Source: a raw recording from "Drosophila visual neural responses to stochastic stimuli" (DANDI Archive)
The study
The authors image neurons of the motion-detection circuit in the optic lobe of living fruit flies during visual stimulation. They alter ion channel expression in single cell types to ask how the timing of inputs to the direction-selective T4 and T5 cells relates to the speed tuning of motion detection. Mi1 is an excitatory medulla input to T4.

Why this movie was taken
It is one of many recordings collected to measure the responses of individual cell types with and without altered channels; it was not chosen for what it shows. A female fly expresses the bacterial sodium channel NaChBac in Mi1. Mi1 neurons carry GCaMP6f (grey, brighter when calcium rises), imaged by two-photon at 930 nm. One panel. The clip is an excerpt (raw frames 4425-5204 of 10105), 4 raw frames averaged per frame, about 0.31 s apart, 0 to 59.69 s, assuming the stated 13 Hz (a series header says 3 Hz). The stimulus shown during the clip is not stored. Scale and orientation are unknown. Frames were already motion-corrected, so jumps or black margins can occur; horizontal stripes or uniform flicker are probably stray stimulus light. Smoothed by 1 px, fixed contrast, no bleaching correction. No labels name structures.

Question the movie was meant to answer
How does calcium in NaChBac-expressing Mi1 neurons change over time during a visual-stimulus session, and where in the field?

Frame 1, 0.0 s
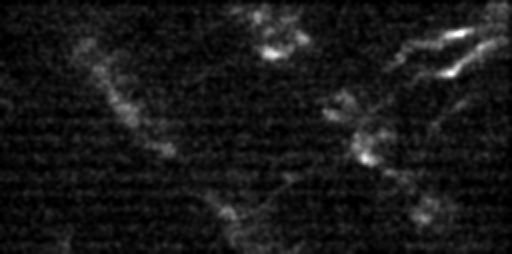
Mi1 neurons repeat across the fly's medulla, about one per visual column, each carrying signals from one point of the visual field. Other work shows that light increments relieve inhibition arising from the photoreceptor-driven L1 cells, partly through glutamate-gated chloride channels [PMC6845231], so Mi1 depolarizes in a graded way, calcium enters through voltage-gated channels, and acetylcholine release onto T4 dendrites rises. T4 compares such inputs with slower or delayed ones from neighbouring points, so Mi1's timing bears on speed tuning. NaChBac, a voltage-gated sodium channel that inactivates slowly, could amplify and prolong Mi1 depolarizations or make them regenerative; in other fly neurons it has also reduced excitability [PMC12487611]. Only comparison with unaltered Mi1 could show which happens here.

At this moment calcium-dependent GCaMP6f signal is uneven across the arbor. Two slender neurites carry short, very bright stretches, and several compact, lobed tufts, probably synaptic arbors within single columns, hold bright spots. A longer, diffuse band of neuropil and a forked process are dimmer, and fine fibres barely exceed background. The slender neurites are probably axons or cell-body fibres, but layers cannot be assigned without orientation.

One frame cannot separate active calcium entry from high resting calcium, more indicator, or a thicker process in the focal plane. Only changes over time, and whether compartments change together, will distinguish these.

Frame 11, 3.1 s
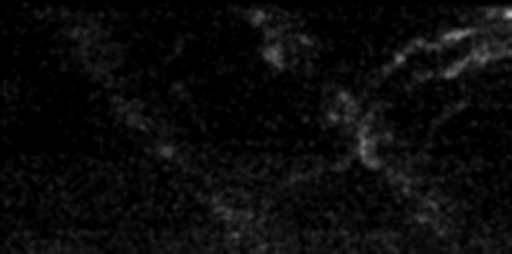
Mi1 cells already show brief calcium rises that follow column outlines, with no lasting change. At 1.2 s the first neurite's bright stretch, the small tuft above the central one and the near part of the arbor beyond the band's lower end rise two- to threefold together, and they do so again at 2.5 s. The second neurite and central tuft also double at 1.2 s, the third neurite and the tuft below the central one peak at 1.5 s, while the middle of the band falls after 1.2 s. A calcium rise spreading through whole cells would group compartments this way; a shift of the focal plane would not easily pick out matching parts in two layers.

The tissue is also displaced from about 0.9 to 2.8 s, and this probably explains why around 2.2 s the second neurite can be followed into the central tuft. The connection itself is informative: a faint fibre continues from that tuft toward the forked process, so these parts probably belong to one Mi1 cell. Mi1 is known to carry dendrites in medulla layers M1 and M5 and outputs in M9/10 [PMC6845231], so tufts and diffuse band could be two such levels.

The background darkens at 3.1 s, so the final dimming cannot be read simply as calcium leaving the cells.

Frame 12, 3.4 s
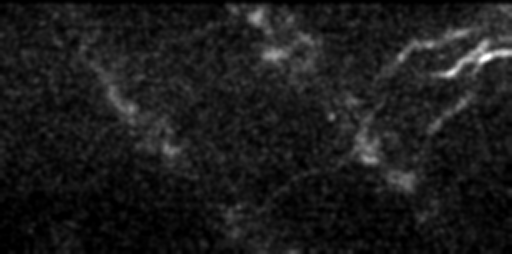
Some Mi1 fibres regain signal within one 0.3 s step while others do not, so the dimming at 3.1 s was neither a lasting nor a uniform fall in calcium. The second neurite and the fibre beside it roughly double, the third neurite doubles with a smaller gain in the tuft below the central one, and the diffuse band recovers. The first neurite's bright stretch and the small tuft stay low. Different cells moving in different directions fit column-specific calcium better than refocusing alone. The background also brightens sharply, so the absolute size of the recovery is uncertain, and GCaMP6f can rise this fast.

The view shows two strands running close together: the second neurite, and a separate fibre beside it with a short spur aimed at the third neurite across a dim gap. The third neurite could be its continuation or another cell's fibre running parallel; the frame does not decide. Such fibres fanning out from a shared bundle toward separate columns are what a columnar cell type like Mi1 should show. The faint fibre leaving the central tuft is visible again, which supports a real process there. NaChBac's contribution cannot be isolated.

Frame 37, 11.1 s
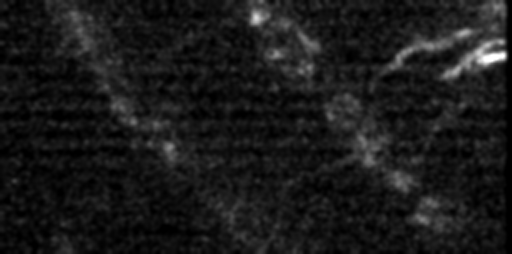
Mi1 cells now show calcium changes that movement alone explains poorly: a rise shared across the field, then activity confined to particular columns. By 5.8 s nearly every column brightens together and in place, without extra background light, as expected if a common input, perhaps a light increment, depolarized many Mi1 cells.

The cells then diverge. At 8.6 s the first neurite's bright stretch, the small tuft above the central one and one spot beyond the lower end of the band are at two to two and a half times their usual level, while most other tufts have dimmed. At 8.9-9.5 s the third neurite and the tuft below the central one rise three- to fourfold together and fall again, the strongest event of the interval and good evidence that they form one cell. By 9.8 s the lower lobes of the uppermost tuft and the band's lower end are bright instead, and at 10.2 s the uppermost tuft's upper spot takes over. Tufts and band arbors that brighten in pairs are probably two layers of one Mi1 cell sharing depolarization along its axon; neighbouring columns would see different points of the stimulus.

At 11.1 s the small tuft persists as a dim ring, so its loss of signal is probably falling calcium. Each column's event lasts about a second or less, but NaChBac's contribution cannot be judged without controls.

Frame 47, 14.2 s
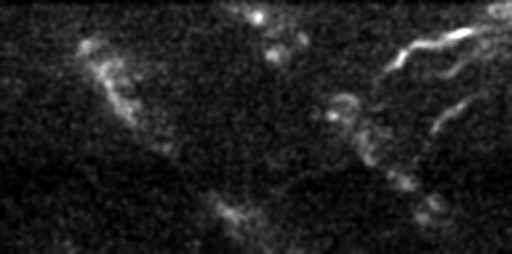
Neighbouring Mi1 cells are active at different times, each lighting its own chain of compartments. From 11.7 to 13.5 s the second neurite stays raised, a curved fibre links it toward the central tuft at 12.6 s, and a thin process continues from that tuft toward the lower band. The central tuft is brightest at 11.7 and 12.6 s, before the neurite fades. By 14.2 s the second neurite and central tuft have dimmed, while the first neurite, the small tuft it points at, the arbor beyond the band and the band's upper and middle parts are bright. A depolarization spreading through one cell's fibre and arbors would produce such pairing, with neighbouring columns responding to different points of the stimulus.

The third neurite rises from half to more than three times its usual level between 11.7 and 12.3 s and returns to it by 12.9 s. The tuft below the central one rises and falls with it, so this is probably one separate Mi1 cell with a transient of about 0.9 s. Tissue is displaced at 12.3-13.2 s, which probably helps expose the curved fibre, but it does not easily account for cells changing in opposite directions. Nothing here isolates NaChBac's effect.

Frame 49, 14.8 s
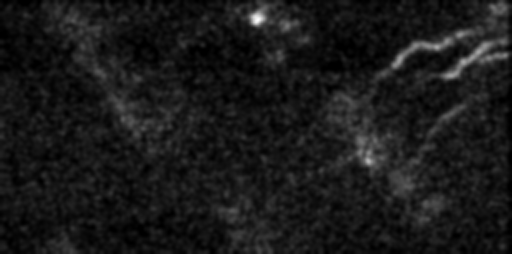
Several Mi1 cells lose signal within 0.6 s, each on its own schedule, so most of this is probably falling calcium rather than tissue slipping out of focus. The small tuft and the first neurite's short bright stretch drop from almost twice their usual level to below it, and the upper band falls about fivefold. Meanwhile the second neurite and central tuft hold or rise slightly, and the image itself hardly shifts. GCaMP6f can decay nearly this fast.

The first neurite appears to hold two fibres. At 14.5 s a longer, even course stays very bright while the short stretch dims, and signal spreads diffusely between the small and central tufts as the small tuft's ring fades. These could be a second Mi1 cell and its arbor, overlapping the first. The fibre beside the second neurite also flares threefold at 14.5 s and is dim by 14.8 s, as a brief transient in another cell would be.

The bright spot in the uppermost tuft peaks at 14.5 s and is still raised at 14.8 s; local calcium could be high there, but so could indicator content. At 14.5 s the third neurite runs almost continuously to the tuft below the central one, supporting their identity as one Mi1 cell.

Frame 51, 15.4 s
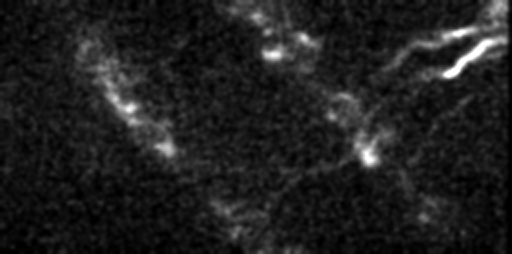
Calcium activity in Mi1 again appears in matched pairs of arbors, passing from one pair to another within about 0.3 s. At 15.1 s the first neurite's bright stretch, the small tuft and the spot beyond the band's lower end brighten together. By 15.4 s the spot has fallen to a third and the small tuft is dimming, while the lower lobes of the uppermost tuft and the band's lower end are bright. The same pairs lit at 8.6 and 9.8 s, and the partners in each are separated by a similar distance and direction, as expected if they are two layers of one column. Two repeats are too few to show a fixed order.

A third column is active at the same time: the second neurite and central tuft are raised one and a half to nearly twofold at 15.1-15.4 s, and the farther part of the arbor beyond the band doubles at 15.1 s. A thin fibre leaves the central tuft roughly parallel to the other pairs and is probably such an interlayer axon.

The small tuft stays sharply ringed as it dims, which favours falling calcium over loss of focus. Neighbouring cells are probably following different points of the stimulus; NaChBac's effect remains unresolved.

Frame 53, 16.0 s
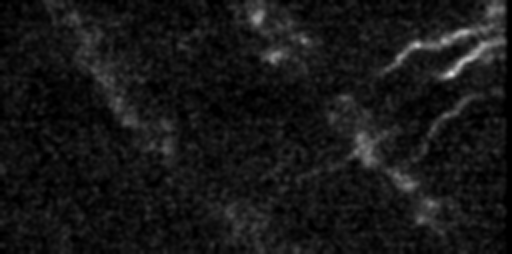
The columns that were active at 15.4 s lose signal within 0.6 s, and another cell begins to recover. The middle and lower band fall about threefold, the uppermost tuft's lower lobes fall with the band's lower end, and the central tuft and second neurite decline together. Because partner arbors in separate layers fall in step while tissue position barely changes, falling calcium probably dominates. The background dims at 15.7 s and changes little afterwards, so stray light is a small part of the fall.

Against this decline, the third neurite climbs from nearly invisible back to about its usual level by 16.0 s, as the tuft below the central one fills in from well below to slightly above its own. Their joint return supports one Mi1 cell, with depolarization probably starting to spread through it. The longer course of the first neurite also strengthens, while the small tuft stays low.

At 15.7 s the thin fibre from the central tuft runs unbroken to an arbor beyond the band's lower end, the best evidence yet that an interlayer axon joins arbors in two layers. No plateau of a second or more is evident, though a NaChBac plateau of a few hundred milliseconds could not be resolved here.

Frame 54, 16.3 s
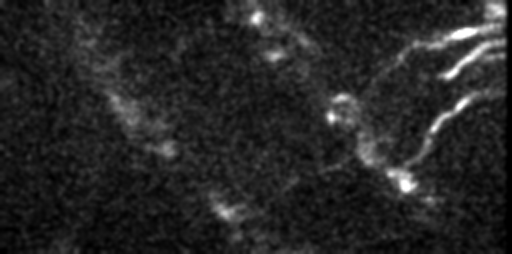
Two Mi1 columns gain signal sharply within 0.3 s, most probably a real calcium rise. The third neurite and the tuft below the central one, already returning together at 16.0 s, reach about three to four times their usual level and now nearly join. This is expected if depolarization spreads between a fibre and its arbor, and it strengthens the case for one cell.

The small tuft regains its ring, with a hot spot on one rim, as the first neurite's bright stretch and the spot beyond the band's lower end brighten, repeating their joint rise at 15.1 s. The thin fibre from the central tuft heads toward the same region, so the arbor there may hold terminals from two neighbouring columns; the central tuft itself changes little.

The background is also at its brightest here, so part of the field-wide gain is stray light. That cannot explain a fourfold rise in one cell beside a nearly unchanged central tuft, and the tissue position is almost unchanged from 16.0 s. The rise is too recent to show whether NaChBac prolongs it.

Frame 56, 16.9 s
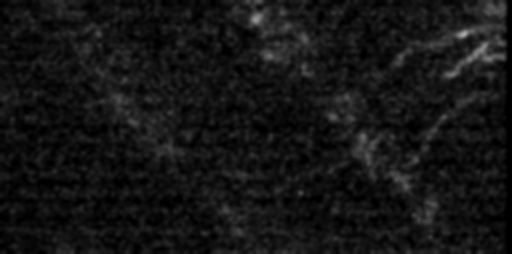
The Mi1 rise is over within 0.6 s, and the whole field then falls quiet. The third neurite loses more than half its signal and the tuft below the central one about a third by 16.6 s, while the first neurite, small tuft and spot beyond the band's lower end are still raised. Their shared fall strengthens the case for one cell. Because the neurite stays traceable over much of its length, falling calcium is plausible, and GCaMP6f can decay this fast.

By 16.9 s every column is near or below its usual level. The background is back at its ordinary brightness and the tissue has hardly shifted, so this field-wide drop probably reflects many Mi1 cells being unexcited at once, though striped stray light adds noise.

The fibre beside the second neurite flares at 16.6 s, nearly threefold, and fades by 16.9 s, as it did around 14.5 s. It is probably another Mi1 cell, briefly active on its own schedule.

No plateau lasts beyond a second. In other neurons NaChBac commonly produces plateaus longer than 100 ms [PMC12487611], and one of a few hundred milliseconds would fit inside these transients, so its absence is not shown.

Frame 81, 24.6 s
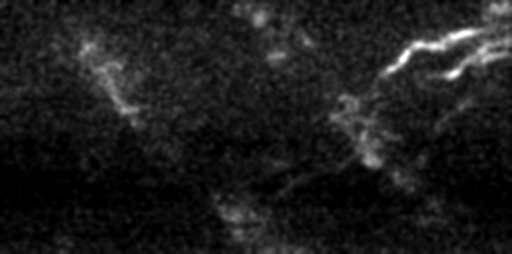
The Mi1 cells fire one column after another from a quiet field, mostly for under a second each, and reveal more of their wiring. The third neurite and the tuft below the central one rise together at 17.8-18.2 s, bright right into the tuft, the clearest evidence that they form one cell; by 18.5 s both are back near or just below their usual level. At 19.1 s the fibre beside the second neurite flares and the lowest tuft doubles.

At 20.6-20.9 s the first neurite's short, intense stretch, the ringed small tuft and the near part of the arbor beyond the band are bright, along with the uppermost tuft's upper spot. At 21.5 s the second neurite, curved fibre, central tuft, interlayer fibre and the farther part of that arbor reach one and a half to two and a half times their usual level, lighting a single Mi1 cell through two layers. The tissue is displaced at this time, which helps show the curved link, but the matched rise in distant arbors favours calcium.

The upper band strengthens separately at 23.4 and 24.3-24.6 s, so it probably belongs to other columns. The first neurite's longer course peaks at 24.6 s with diffuse signal between the small and central tufts, probably the overlapping cell. A NaChBac plateau remains undemonstrated.

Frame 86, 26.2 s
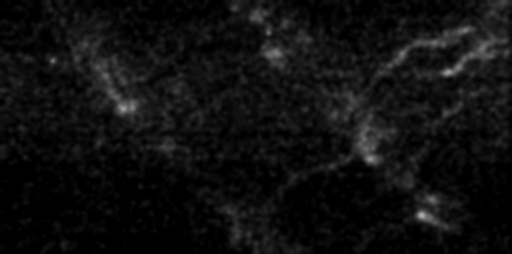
Mi1 cells across most columns are active within half a second, then lose signal in about 0.6 s. At 24.9 s the first neurite with the small tuft and near arbor, the second neurite with the central tuft and its interlayer fibre, the uppermost tuft's upper spot and the fibre beside the second neurite all rise to about two to three times their usual level. At 25.2-25.5 s the third neurite and the tuft below the central one join, as the fibre beside the second neurite and the upper spot fall. A shared input could depolarize many columns this way, each with its own timing. The background is also brightest at 25.5 s, so part of the late, field-wide gain is stray light.

By 26.2 s the neurites are much dimmer yet mostly traceable, which makes falling calcium plausible, although the background darkens too. Only the lowest tuft clearly gains, with a bright streak, as expected for a separate column becoming active.

The longer course of the first neurite now passes the small tuft toward the central one. It probably belongs to the overlapping cell whose arbor lies between those tufts, while the second neurite, which rose and fell with the central tuft and its interlayer fibre, supplies that tuft.

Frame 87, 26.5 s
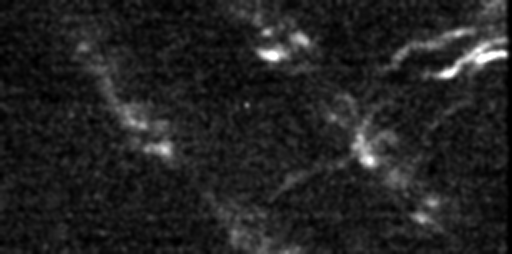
Two Mi1 columns switch on within 0.3 s while others stay low, so a calcium rise in particular cells is the likeliest cause. The second neurite, the central tuft with a hot spot and the farther part of the arbor beyond the band all more than double together, with the interlayer fibre visible between them: one cell lighting through both layers. The lower lobes of the uppermost tuft and the band's lower end rise three- to fourfold in the same step, again a matched pair. The first neurite's bright stretch and the small tuft only return to their usual level, and the third neurite falls. A light increment at particular points in visual space could depolarize some columns this way, and GCaMP6f can rise this quickly.

The fibre beside the second neurite becomes four times brighter, repeating flares at 14.5, 16.6 and 24.9 s. It does so here while the third neurite fades, so it is probably a further Mi1 cell.

The background brightens and the tissue shifts slightly, so neither the size of the rise nor small changes of outline should be over-read. NaChBac's effect remains unresolved.

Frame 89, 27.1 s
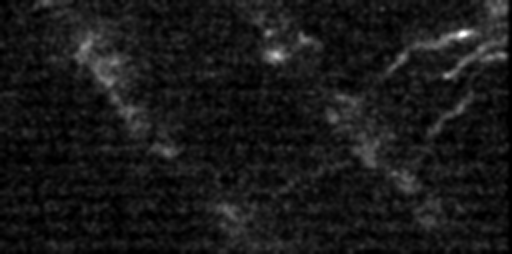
The Mi1 columns recruited at 26.5 s fall back within 0.6 s, each pair of layers together. The second neurite drops to about a third, the central tuft to less than half, having already lost its hot spot at 26.8 s, and the farther arbor beyond the band declines with them. The uppermost tuft's lower lobes and the band's lower end hold up better at 26.8 s and then fall in step. The fibre beside the second neurite declines more slowly. Because partners in separate layers decay together while the second neurite stays traceable and the tissue hardly moves, falling calcium is the likeliest cause, although stray-light stripes at 27.1 s add noise.

Other cells move the opposite way. The longer course of the first neurite brightens at 26.8 s, the upper band doubles by 26.8-27.1 s, and the third neurite recovers modestly to just above its usual level. A stimulus passing between columns could do this.

At 26.8 s the interlayer fibre curves into the arbor beyond the band's lower end, supporting that connection. No plateau of a second or more is evident.

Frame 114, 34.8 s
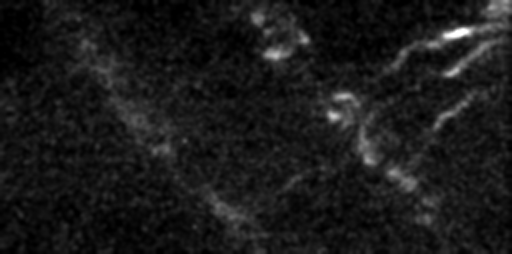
Mi1 columns keep firing brief, separate events, and one cell can now be traced through nearly all its compartments. The third neurite and its tuft brighten together at 28.3-28.6 s. At 29.2 s the second neurite, central tuft, interlayer fibre and farther arbor beyond the band all more than double while the third neurite is nearly invisible; by 29.5 s the longer course of the first neurite is strongest. At 31.4-31.7 s the small tuft and near arbor are bright with the first neurite's short stretch, alongside the uppermost tuft's lower lobes and the band's lower end.

The second neurite continues through a curved fibre into the central tuft at 32.3 s, when the tissue is displaced and the cell's signal is ordinary, so this view shows anatomy rather than activity. At 33.5 s that tuft is bright and ringed, and the interlayer fibre leaves it toward the arbor beyond the band's lower end. This supports one Mi1 cell arborizing in two layers. By 34.8 s it has partly dimmed, and the first neurite's stretch and the small tuft are bright together, as a column of their own.

All neurites are weak at 30.8 s while the uppermost tuft's upper spot and the middle of the band stay bright, which argues against a uniform calcium fall.

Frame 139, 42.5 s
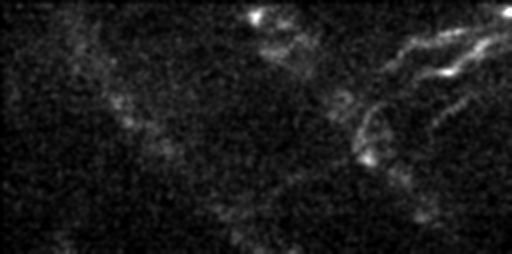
One Mi1 column rises and falls as a unit while its neighbours follow their own course, the best sign here of a calcium change confined to one cell. At 37.2 s the first neurite's intense stretch, the small tuft and the near part of the arbor beyond the band's lower end are at two to three times their usual level. By 37.8 s all three are below it, and they stay low at 38.8 s. The second neurite is about the same at 37.2 and 38.8 s, with a brief peak at 38.5 s together with the central tuft, while the third falls from its own peak at 37.2 s. Such a shared fall fits the first neurite supplying the small tuft.

At 39.1-39.4 s the uppermost tuft's lower lobes and the band's lower end brighten together, reaching two and a half to three and a half times their usual level, the strongest event yet in that pair, with the short stretch and second neurite ordinary or dim.

Tissue then shifts: the third neurite vanishes by 40.0 s, and at 40.3-41.2 s the displaced view exposes the second neurite running unbroken into the central tuft, confirming that link. By 42.5 s the neurite and a spot in its tuft stand out again but are near their usual level. No sustained plateau is seen.

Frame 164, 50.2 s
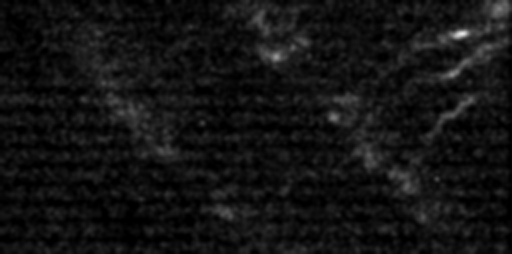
Activity passes among several Mi1 columns, while a displaced view exposes one cell's wiring. The second neurite runs unbroken into the central tuft at 44.9 and 46.2 s. The tissue is shifted then and the neurite itself is near its usual level, but the tuft holds a hot spot and is about one and a half times brighter than usual, so modest activity is likely. By 47.7 s the spot has gone. It was also weak at 43.7 s, so a continuous plateau is unsupported.

At 47.7 s the uppermost tuft's lower lobes and the band's lower end are bright. By 48.9 s they have faded, and the first neurite, small tuft and nearer part of the arbor beyond the band are bright instead, together with the uppermost tuft's upper spot and the middle and upper band. This sequence runs opposite to earlier ones, so the pairs recur but no order is fixed.

The arbor probably contains two columns: its farther part is relatively brighter at 46.2 s with the central tuft, its nearer part at 48.9 s with the small tuft. At 49.8 s the first, third and uppermost columns peak together. By 50.2 s most have fallen back under striped stray light, with the third neurite still somewhat raised.

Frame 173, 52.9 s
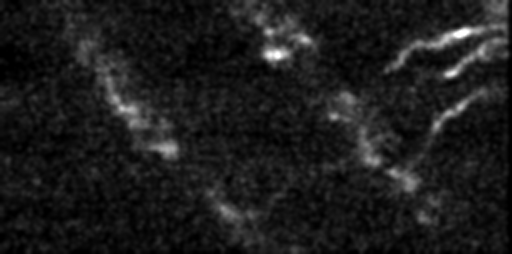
One Mi1 cell rises as a unit, modestly then clearly, before neighbouring columns take over. The second neurite, central tuft, interlayer fibre and farther part of the arbor beyond the band are slightly raised at 50.5 s and low at 51.1 s. From 51.7 to 52.3 s the neurite and central tuft reach about one and a half times their usual level, the farther arbor joining by 52.0 s. Depolarization spreading along one cell's axon would link them this way. At 51.1 s the uppermost tuft's upper spot is bright instead, a different column.

By 52.9 s the cell is back to its usual level and its interlayer fibre is almost lost. The first neurite's bright stretch, the small tuft's ring and the arbor's nearer part return, supporting the suggestion that the arbor holds two columns. The uppermost tuft's lower lobes and the band's lower end recover together, and the third neurite more than doubles with the tuft below the central one.

The tissue stays in nearly the same position from 51.1 to 52.9 s, so this change of active columns is more likely calcium than refocusing. Each rise lasts about a second or less.

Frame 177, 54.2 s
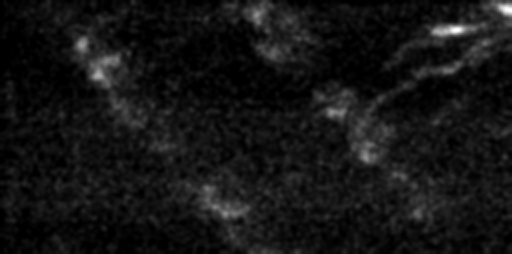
The Mi1 cell of the second neurite and central tuft rises and falls as a unit within about a second. After a general dimming at 53.2 s, its neurite and tuft brighten two- to threefold by 53.5 s, with a hot spot, forked branches and an interlayer fibre reaching the farther part of the arbor beyond the band, which rises with them. The third neurite fades meanwhile and the small tuft barely changes, so a shared gain in light cannot explain this; depolarization spreading along one axon could.

By 54.2 s the neurite has dimmed to less than half its usual level yet can be traced unbroken into its dimmer tuft, which favours falling calcium. The tissue has also begun to shift, as it did when this link showed before, so part of the final drop may be focus, and the first neurite keeps only its short intense stretch.

The arbor's nearer part now holds sharper signal with that stretch, the small tuft is near its usual level, and the uppermost tuft's lower lobes and the band's lower end have dimmed together, supporting both pairs. The upper band brightens separately, probably other columns. No plateau of a second or more is seen.

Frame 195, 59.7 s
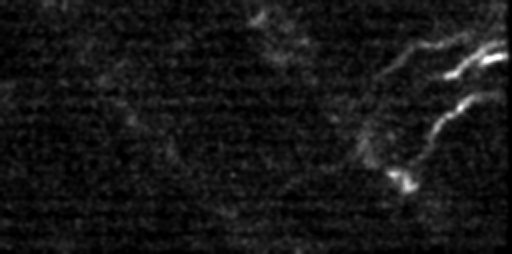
The Mi1 cell of the third neurite ends the clip strongly active while most other columns are weak, the latest in a series of brief, column-sized events. At 58.5-58.8 s the lowest tuft reaches nearly four times its usual level. The upper spot of the uppermost tuft is doubled, and the middle of the band is bright with it at 58.5 s. By 59.7 s the lowest tuft is nearly dark, and the third neurite and the tuft below the central one have brightened together to about three times their usual level and almost join. Depolarization spreading along one axon would do this, with neighbouring columns probably seeing different points of the stimulus.

At 56.9 and 59.7 s the fibre beside the second neurite flares while the first neurite shows its longer, even course rather than its short intense stretch. The tissue shifts little at either time, so the flare is more likely a further Mi1 cell than a change of plane; the two courses of the first neurite probably belong to two overlapping cells.

The lower lobes of the uppermost tuft brighten with the band's lower end at 56.9 s. At 58.8 s it is the tuft's other part that is bright, so the tuft probably holds two columns and the earlier pairing stands. Whether NaChBac alters Mi1's timing needs stimulus records and controls.

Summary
Mi1 cells carry light-increment signals from single points of visual space to T4, and GCaMP6f reports the calcium that accompanies their depolarization. Here individual Mi1 columns flickered on and off, typically for about 0.6 s, to two to four times their usual level. Parts of one column rose and fell together: the first neurite's short bright stretch with the small tuft and the near part of the arbor beyond the band (correlations 0.83-0.90); the second neurite with the central tuft (0.81), interlayer fibre and farther arbor; the third neurite with the tuft below the central one (0.78); and the lower lobes of the uppermost tuft with the band's lower end (0.79). Different columns were nearly independent (median 0.11). A broad shared rise came at 5.8 s, weaker ones at 14.2-14.5 and 24.9-25.5 s, and quiet at 16.9 s.

These groups match Mi1's plan of dendrites in M1 and M5 and outputs in M9/10 [PMC6845231], so they are probably single cells sharing depolarization along one axon. Brain displacement recurred about every 10 s and exposed the link between second neurite and central tuft (41.2, 44.9 s), but it explained at most 14% of the variation in the main neurites, tufts and band arbors.

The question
The movie answers this well for time and place. In time, brief transients recurred every few seconds from a baseline. Mean signal in most compartments was about 10-20% lower in the second half, which could be bleaching, slow focus change or less activity. In place, activity was usually confined to one column or a few at a time, across two layers. Clear cases are 8.9-9.5 s (third neurite), 21.5, 29.2 and 53.2-54.2 s (second neurite and central tuft), 37.2-37.8 s (first neurite and small tuft) and 39.4 s (uppermost tuft and band end). Fine focus shifts and 0.31 s sampling still limit kinetics.

No plateau of more than a second or two appeared, but NaChBac plateaus in other neurons are reported as longer than 100 ms [PMC12487611], and ones of a few hundred milliseconds could hide inside these transients. Events in a Mi1 clip with altered eag channels were about as brief (0.7 s). Without unaltered controls or stimulus times, NaChBac's effect is unknown, and the uncertain frame rate makes durations provisional.

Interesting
1. The uppermost tuft holds two independent columns (correlation 0.08). Its lower lobes pair with the band's lower end (9.8, 15.4, 39.4, 47.7 s), its upper spot with the middle of the band (58.5 s). Each pair is probably two layers of one Mi1 cell. Confidence is high for separate columns, moderate for single cells; sparse labelling with volumetric imaging would test it.

2. Neighbouring columns fluctuated independently here, more so than in another recording from the same fly. A stimulus with independent local contrast could do this, as could NaChBac-driven spontaneous events in single cells. Confidence is low between these. Recording in darkness, and aligning traces to the stimulus, would separate them.

3. The fibre beside the second neurite flared repeatedly (among others 14.5, 16.6, 24.9, 56.9, 59.7 s) without extra tissue displacement at onset. It is probably another Mi1 cell, with moderate confidence; its place near the field's edge means a movement effect is not excluded. A red reference channel and fast z-stacks would decide.

